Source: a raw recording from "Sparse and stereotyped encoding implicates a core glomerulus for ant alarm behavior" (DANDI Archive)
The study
The authors image odour-evoked calcium in the antennal lobe, the first smell centre of the brain, in living clonal raider ants (Ooceraea biroi). They ask how alarm pheromones are represented across its glomeruli and how alike this is between individuals.

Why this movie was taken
It is one of many recordings in the unilateral alarm pheromone set, in which ants received alarm pheromones, with paraffin oil as negative control. It was not chosen for what it shows and may be uneventful. A worker 98-104 days into adulthood expresses GCaMP6s in olfactory sensory neurons (ObirOrco-QF2, 15xQUAS-GCaMP6s); brightness rises with calcium in their axons. Right antennal lobe, two-photon; up is lateral and right anterior, unless rotated or mirrored. The alarm pheromone 4-methyl-3-heptanone (12%) is given from 2.3 to 7.3 s. 40 volumes, about 1.2 s apart, 0 to 47.18 s; 0.385 µm per pixel. Left: fluorescence, maximum projection of 8 of 33 planes (35-140 µm deep), so depth is lost; dim planes were brightened. Right: largest dF/F among planes against the first two volumes, black 0% or less, white +150%; falls are hidden. Sideways shifts were corrected, but movement, depth drift or bleaching can remain and cause speckle, patches or bright edges.

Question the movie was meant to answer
Does fluorescence in the antennal lobe change around the odour stimulus and, if so, where, when and for how long?

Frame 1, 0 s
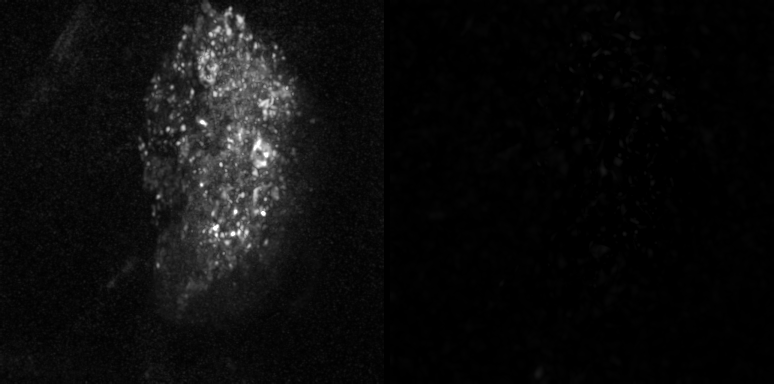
The olfactory sensory neurons of the ant's antenna send their axons into this antennal lobe, where terminals carrying the same receptor are thought to converge on shared glomeruli. In this ant species there are about 500 glomeruli. An odorant opens Orco-containing receptor channels in the antenna, spikes travel down the axons, and calcium enters the terminals and drives transmitter release onto projection neurons and local interneurons. Only the Orco-expressing sensory axons carry GCaMP6s, so the recording reports the lobe's input, not its output. The coming 4-methyl-3-heptanone pulse tests which glomeruli receive this alarm signal: a few dedicated ones or a broad set.

No odour has arrived yet, and the axons are at rest. Their basal GCaMP6s fluorescence fills an elongated, densely innervated neuropil, dimmer toward its medial end. The many bright puncta and few ring-like clusters are probably axon swellings, indicator accumulations or glomerular rims, so their brightness does not by itself mean activity; individual glomeruli overlap in the projection. The dF/F map is nearly black, with only faint scattered specks and no glomerulus-sized patch. Because this volume is half of its own baseline, that flatness sets the reference and cannot rule out steady spontaneous firing.

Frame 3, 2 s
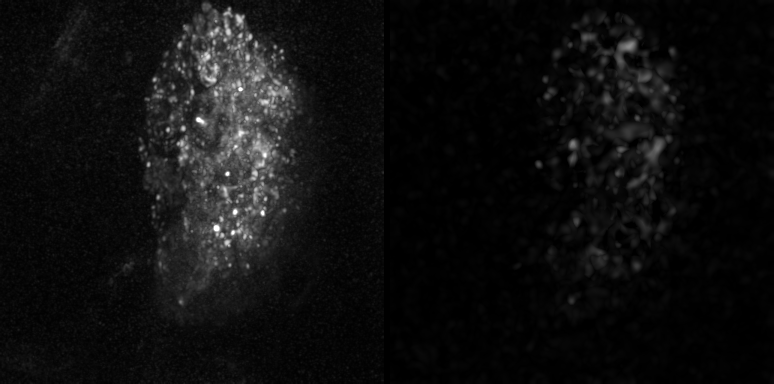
The lobe shows no clear odour response yet; what changes here is better explained by the tissue shifting slightly in depth. This volume, at about 2.4 s, falls right at valve opening, so vapour has had little time to reach the antenna, open receptor channels and load the axon terminals with calcium. Weak dF/F gains nevertheless appear throughout the innervated neuropil, as small spots and streaks with a few larger patches toward the anterior side. At the same time, the ring-like cluster near the anterior edge loses its bright outline while separate puncta brighten elsewhere. Axons trading places in the imaging planes would produce this mixture, whereas calcium entry should raise whole glomeruli and leave their structure in place.

An early response could be hidden in the larger anterior patches. If receptor input drives them, they should strengthen and hold their shape during the pulse. This is also the first volume outside the baseline, so some added speckle is expected.

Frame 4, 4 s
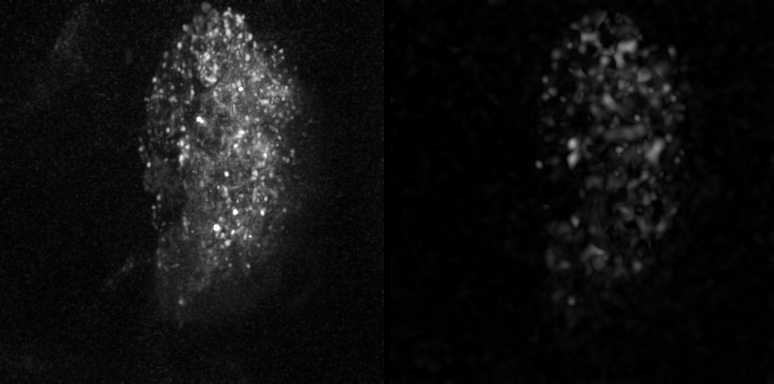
No odour-specific input has clearly separated from background yet, although the pulse has now run for a little over a second, time enough for vapour to reach the antenna and calcium to begin loading the axon terminals. The dF/F patches seen at valve opening stay in place and strengthen modestly. These include the anterior patch, the short band across mid-lobe and the patches near the lateral end. Two adjoining spots on the posterior side gain most.

This partly passes the test I set, so weak early receptor input remains possible. But small puncta gain over much of the lobe too, while one of the brightest puncta in mid-lobe dims. The growing patches also began too early for the odour to explain easily. Slow depth drift in one direction would likewise make the same patches grow steadily. Calcium entry should outpace this trend within whole glomeruli and relax after the odour ends; drift should persist.

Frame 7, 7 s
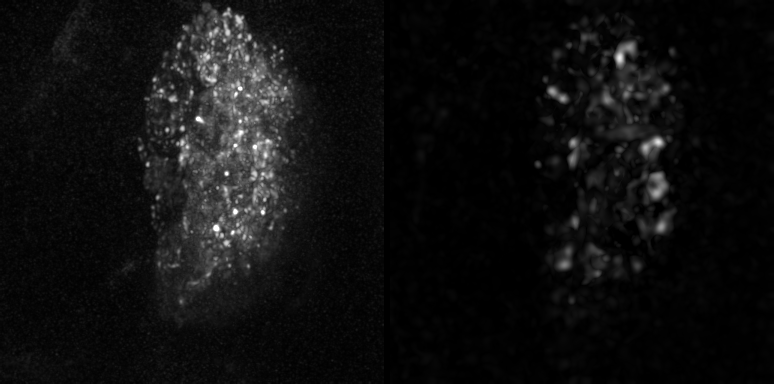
Calcium is probably now rising in a few groups of sensory axon terminals along the anterior side of mid-lobe, the first convincing candidate for an odour response. A compact, rounded patch with a dimmer centre emerges at about 6 s where only faint signal lay before, and it strengthens through the last volume. Its lateral neighbour dips at about 5 s, then recovers and brightens sharply; another patch, on its medial side, grows more gradually. In the lateral half, an elongated patch at the posterior edge also rises between about 4 and 6 s and then holds, while fine speckle fades by about a quarter. One steady drift does not easily explain such different time courses.

The rounded form suggests a glomerulus with terminals concentrated in its outer layer, as in most honeybee glomeruli [PMC3807565], though the projection cannot confirm this. The onset, about 2.5 to 4 s after valve opening, is slow; vapour travel and GCaMP6s kinetics might contribute. A local depth shift remains possible, because the posterior pair dips at about 5 s and rebounds together with the lateral neighbour. Decay after valve closure will be the test.

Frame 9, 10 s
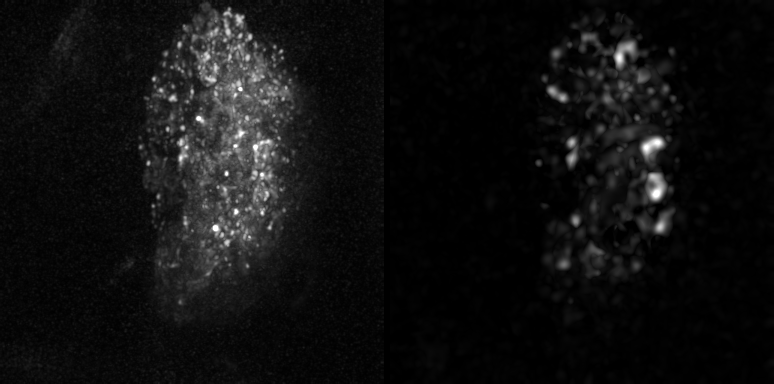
Calcium probably keeps building in the sensory terminals along the anterior side of mid-lobe, even though the valve closed at 7.3 s. The rounded patch and its lateral neighbour both strengthen by almost half by about 8.5 s and remain as strong at 9.7 s. The neighbour fills out into a thick hook, while the rounded patch keeps its dimmer centre and gains most on its medial rim, which nears the top of the displayed range. The third, more medial patch gains by about a third over the two volumes.

The gain is not confined to these sites: the posterior pair jumps at 8.5 s by a similar proportion or more, then partly falls back, and the lateral hook-shaped patch gains about a fifth, while a patch at the medial-posterior end fades. The posterior pair reverses within one volume, as a small tissue movement could make it do; the anterior patches hold, which still favours selective receptor input. Vapour lingering around the antenna, continued receptor firing or slow GCaMP6s kinetics could prolong the rise, but this movie cannot separate them. Faint, diffuse bands also cross mid-lobe, too weak to call a response. The decay I set as the test has not begun.

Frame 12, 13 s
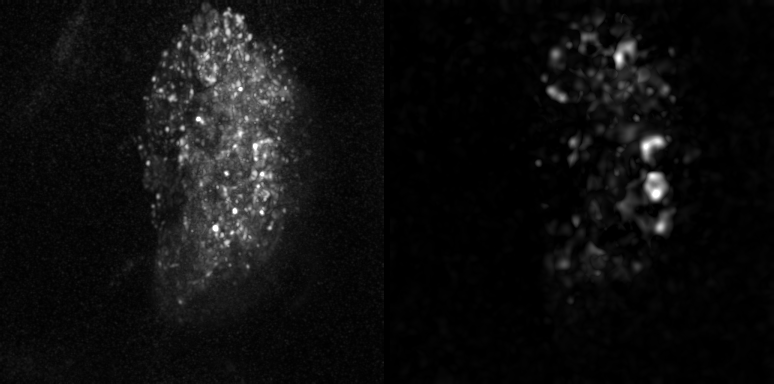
Calcium in the anterior mid-lobe terminals has probably stopped climbing and is holding at a plateau about 6 s after valve closure. The rounded patch stays as strong, with its rim slightly more even around the dim centre, while its lateral neighbour keeps its hook shape but thins a little. The more medial patch is nearly level. GCaMP6s unbinds calcium slowly, but usually within a few seconds, so its kinetics alone become a weaker explanation. Vapour clinging to the antenna, continued receptor firing or a lasting shift in depth would fit better.

Elsewhere the posterior pair fades, mostly by about 12 s, and the faint mid-lobe bands weaken. A new dim, diffuse patch appears just posterior and medial to the rounded one at 12 s and persists; weak late input or tissue shift could cause it. Such mixed gains and losses fit selective input only in part, and the main patches still have not passed the decay test.

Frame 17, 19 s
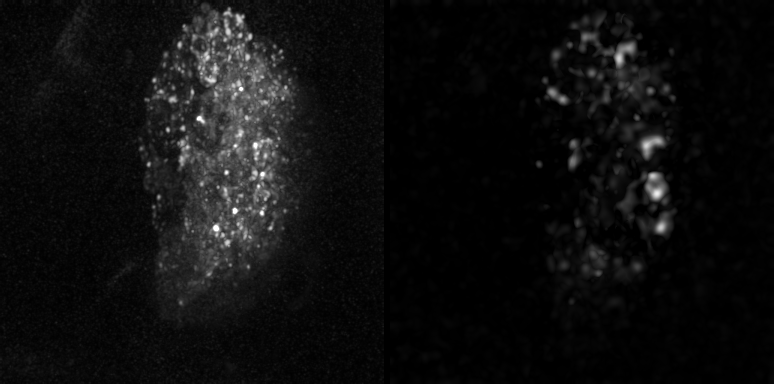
Calcium in the anterior mid-lobe terminals may be starting to clear, about 10 s after valve closure, but slowly and unevenly. The rounded patch holds until about 15 s, then dims modestly by 19 s while keeping its place, its rim and its dim centre. Its hook-shaped lateral neighbour loses more, mostly in one step near 17 s, whereas the more medial patch barely falls. Different glomeruli could clear at different rates if their receptors differ in how long they keep firing to residual vapour.

The 17 s step weakens that reading for the hook: in the same volume the posterior pair, which had faded, brightens again and only partly subsides by 19 s. Opposite changes on two sides of the lobe, long after the odour, fit a small tissue movement better than new receptor input. The rounded patch's gradual decline is therefore the better evidence for calcium clearance, though bleaching or drift could contribute. The decay test is only partly met, since strong signal remains.

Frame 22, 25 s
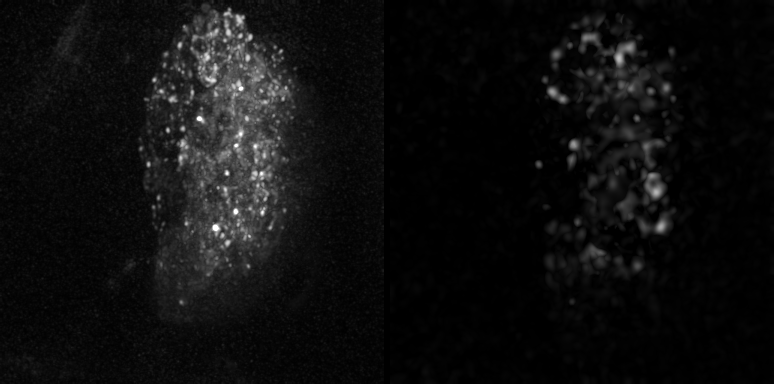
Calcium is probably clearing from the anterior mid-lobe terminals, now clearly in the two stronger patches and less so in the third. The rounded patch dims gradually, mostly after 22 s, and keeps its outline and dim centre. Its hook-shaped neighbour weakens over several volumes until only a faint remnant is left at 25 s, so its fall is no longer just the single step near 17 s. The more medial patch loses little. Such a loss without displacement fits receptor firing winding down as residual vapour leaves the antenna, 14 to 18 s after valve closure.

The lateral hook-shaped patch barely changes, as expected of a lasting depth offset and not of odour input; uniform bleaching would not spare it either. Yet diffuse bands across mid-lobe strengthen from about 23 s, and faint lateral speckle increases. New odour input this late is unlikely, so continuing tissue drift probably contributes, and could account for part of the anterior decline too.

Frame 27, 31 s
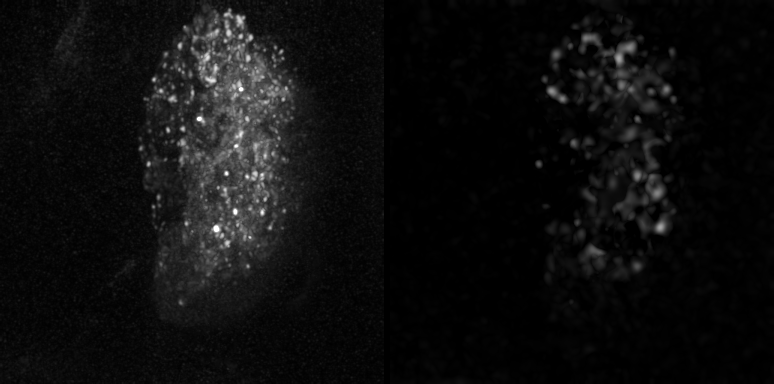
Calcium in the anterior mid-lobe terminals probably continues its slow fall, though tissue movement now blurs the reading. The rounded patch weakens only slowly through about 29 s, then loses much of its bright medial rim at 30 s and stays dimmer at 31 s, with its dim centre still visible. The hook-shaped neighbour persists only as a thin, fluctuating arc. The more medial patch changes little here, but about 24 s after valve closure it has lost almost a third of its peak. It may therefore combine a slower calcium decline with a depth offset and some bleaching.

The 30 s step is not clean clearance. Small spots appear beside the rounded patch at 30 s and differ in position at 31 s, where one lies at its posterior-lateral edge. Oblique, fibre-like streaks also become visible across mid-lobe at 29 and 31 s, probably axon bundles shifting into the sampled planes. New odour input should not do this, so I would not use the step to time calcium decay. The fine structure of the lobe partly returns at 31 s while the rim does not recover, so some real loss of calcium is likely. The lateral hook-shaped patch also slips a little, and is well below its own peak.

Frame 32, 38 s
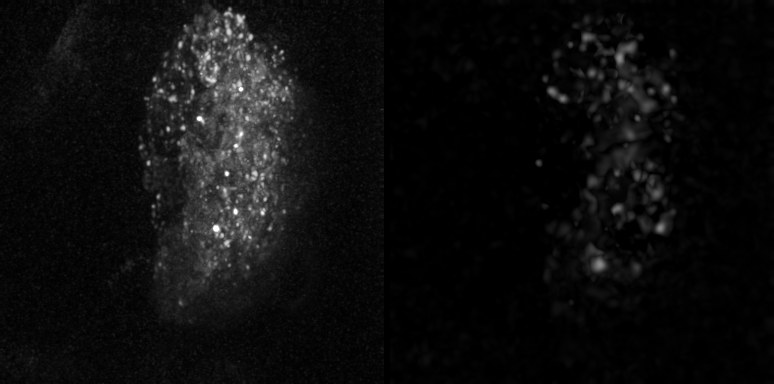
Sensory terminals near the medial end of the lobe probably have a calcium rise here, about 28 s after valve closure, too late for a direct response to the pulse. A compact, rounded spot about 4 µm wide appears in a single volume at about 35 s, beside a dim patch that was already there, then weakens by about a quarter to a third by 38 s while staying in place. It is by far the largest change in the lobe at that volume, and the surrounding axons keep their positions. Such a fast, local onset with slower decay fits a spontaneous burst of receptor firing reported by GCaMP6s, although a very local shift of axons into the sampled planes cannot be excluded.

Along the anterior side of mid-lobe, the arc left of the hook breaks into scattered spots by 35 s, while the rounded patch dims further but keeps part of its rim. The more medial patch also drifts down slightly. At 38 s the diffuse patch beside the rounded one breaks up, a small bright spot appears there, and oblique streaks cross mid-lobe, so movement still contaminates the decay.

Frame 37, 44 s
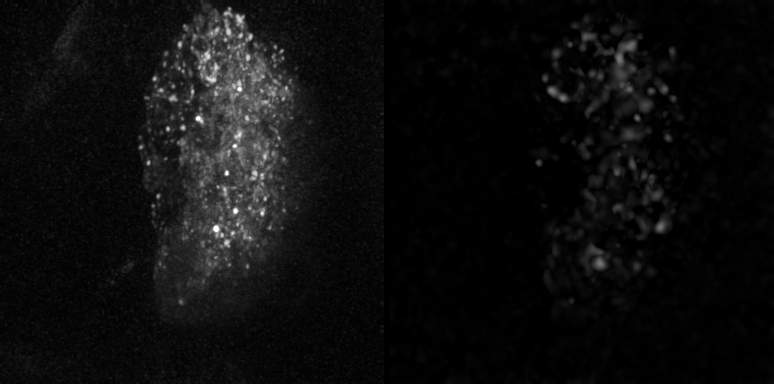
The anterior mid-lobe terminals are probably near the end of their slow calcium decline. The rounded patch dims further, leaving a weak remnant of its rim by 42 to 44 s, about 35 s after valve closure. Its medial neighbour and the lateral hook-shaped patch also weaken and now stand at about half their peaks. Neither is therefore a fixed depth offset; a slow calcium decline, bleaching and drift could each contribute. The small spot that appeared posterior and medial to the rounded patch at 38 s holds until about 40 s, then fades.

The diffuse mid-lobe bands are strong at 39 s, nearly gone at 42 s and partly back at 44 s. Such waxing and waning across a wide area, with no new stimulus, suggests tissue moving in and out of the sampled planes, perhaps with body or muscle movement.

The medial-end spot has lost about 40% of its peak in the 8 to 9 s since it appeared. A burst of firing followed by slow calcium clearance would produce this decline, and the anterior patches also fell slowly after the pulse; a lasting depth shift would more likely have stayed level.

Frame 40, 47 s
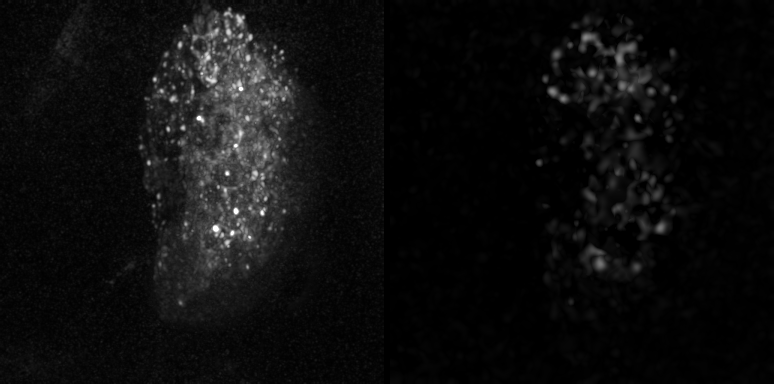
The anterior mid-lobe terminals show no clear further clearance. The remnant of the rounded patch persists as a broken ring of small spots, and the more medial patch is almost level, about 40 s after valve closure, at less than half its peak. What is left this late probably owes more to a depth offset than to continued receptor firing.

Near the medial end, the spot that appeared at about 35 s persists to the end, still well above its level before that rise. The dim patch beside it and a weaker spot anterior to it brighten at 45 s, but both were already present and have fluctuated before, so they need no new calcium entry. The diffuse mid-lobe band breaks into smaller patches at the same time, as slight tissue movement would make it do.

Overall, the best odour-response candidates remain the rounded patch and its hook-shaped neighbour: they rise late in the pulse, hold until about 15 s and decline unevenly over tens of seconds. The more medial patch, which rises over the same period and declines more slowly, is a weaker third candidate. That suggests selective receptor input, but with so much movement, repeat trials and a paraffin-oil control are needed to confirm it.

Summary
The olfactory sensory axons bring odour information from the antenna to the glomeruli, where calcium entry releases transmitter onto projection neurons and local interneurons. GCaMP6s is in the axons alone, so this movie reports input to the lobe. At about 2.4 s, scattered gains appear while a ring-like axon cluster at the anterior edge loses its bright outline and fine structure changes across the lobe. This points to a depth shift before odour could act. Between about 5 and 7 s, a rounded patch with a dim centre emerges along anterior mid-lobe, and its hook-shaped lateral neighbour brightens; a weaker patch on the medial side grows more gradually. They strengthen until about 10 s, after the valve closes at 7.3 s, and largely hold until 15 s. The hook then falls to a faint remnant by 25 s, the rounded patch dims unevenly to a broken ring by 47 s, and the medial patch falls to less than half its peak. Calcium entering a few glomeruli probably explains much of this. Fluctuating mid-lobe bands, lateral patches that fade only partly and a 9% loss of lobe fluorescence show that tissue movement and probably bleaching contribute.

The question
Yes, probably, at a few sites. The best candidate for an odour response is the rounded patch in anterior mid-lobe, strong at 7 and 19 s, weaker at 31 s and nearly gone at 47 s. Its hook-shaped neighbour follows a similar rise but falls sooner. It is less secure here because it overlies the ring-like cluster that dimmed at valve opening, and its projected fluorescence never exceeds the starting level. The medial patch is a third, weaker candidate. In a second trial of the same odour in this ant, signal rises at closely matching positions between about 6 and 8.5 s and then declines over tens of seconds, which chance movement would hardly repeat. Most of the lobe shows no comparable rise and fall. This fits the sparse alarm-pheromone responses known in this species, with a median of two responding glomeruli to 4-methyl-3-heptanone in two-month-old workers and four in two-week-old ones [PMC11265976]. Onset is about 2.5 to 4 s after valve opening, and the slow decline overlaps with drift, so exact duration and glomerulus number remain unresolved. Without the oil control, odour specificity is not established.

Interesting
1. The rounded patch gains mainly at its rim (7 and 19 s). Sensory terminals may occupy a glomerulus's outer layer, leaving the core to other neurites, as in most honeybee glomeruli [PMC3807565]. Moderate confidence in the ring, low in the anatomy, since a shifted edge could look similar. Test with single-plane imaging and synaptic or projection-neuron labelling.

2. The candidate signal outlasts the pulse by tens of seconds, longer than GCaMP6s kinetics should explain. Sustained receptor firing or clinging vapour could keep an alarm signal active. Moderate confidence that it outlasts the pulse, since the repeat trial also declines slowly; low in the cause, given the drift. Test with antennal recordings, a photoionisation detector for vapour, and a calcium-insensitive reference fluorophore.

3. A spot near the medial end appears in one volume at about 35 s, without new odour, and loses about 40% by 44 s. The rest of the lobe barely changes at its onset, so spontaneous receptor firing is more likely than movement. Low to moderate confidence, since a very local shift could look similar. Test with long no-odour recordings, faster volumes and antennal nerve transection.

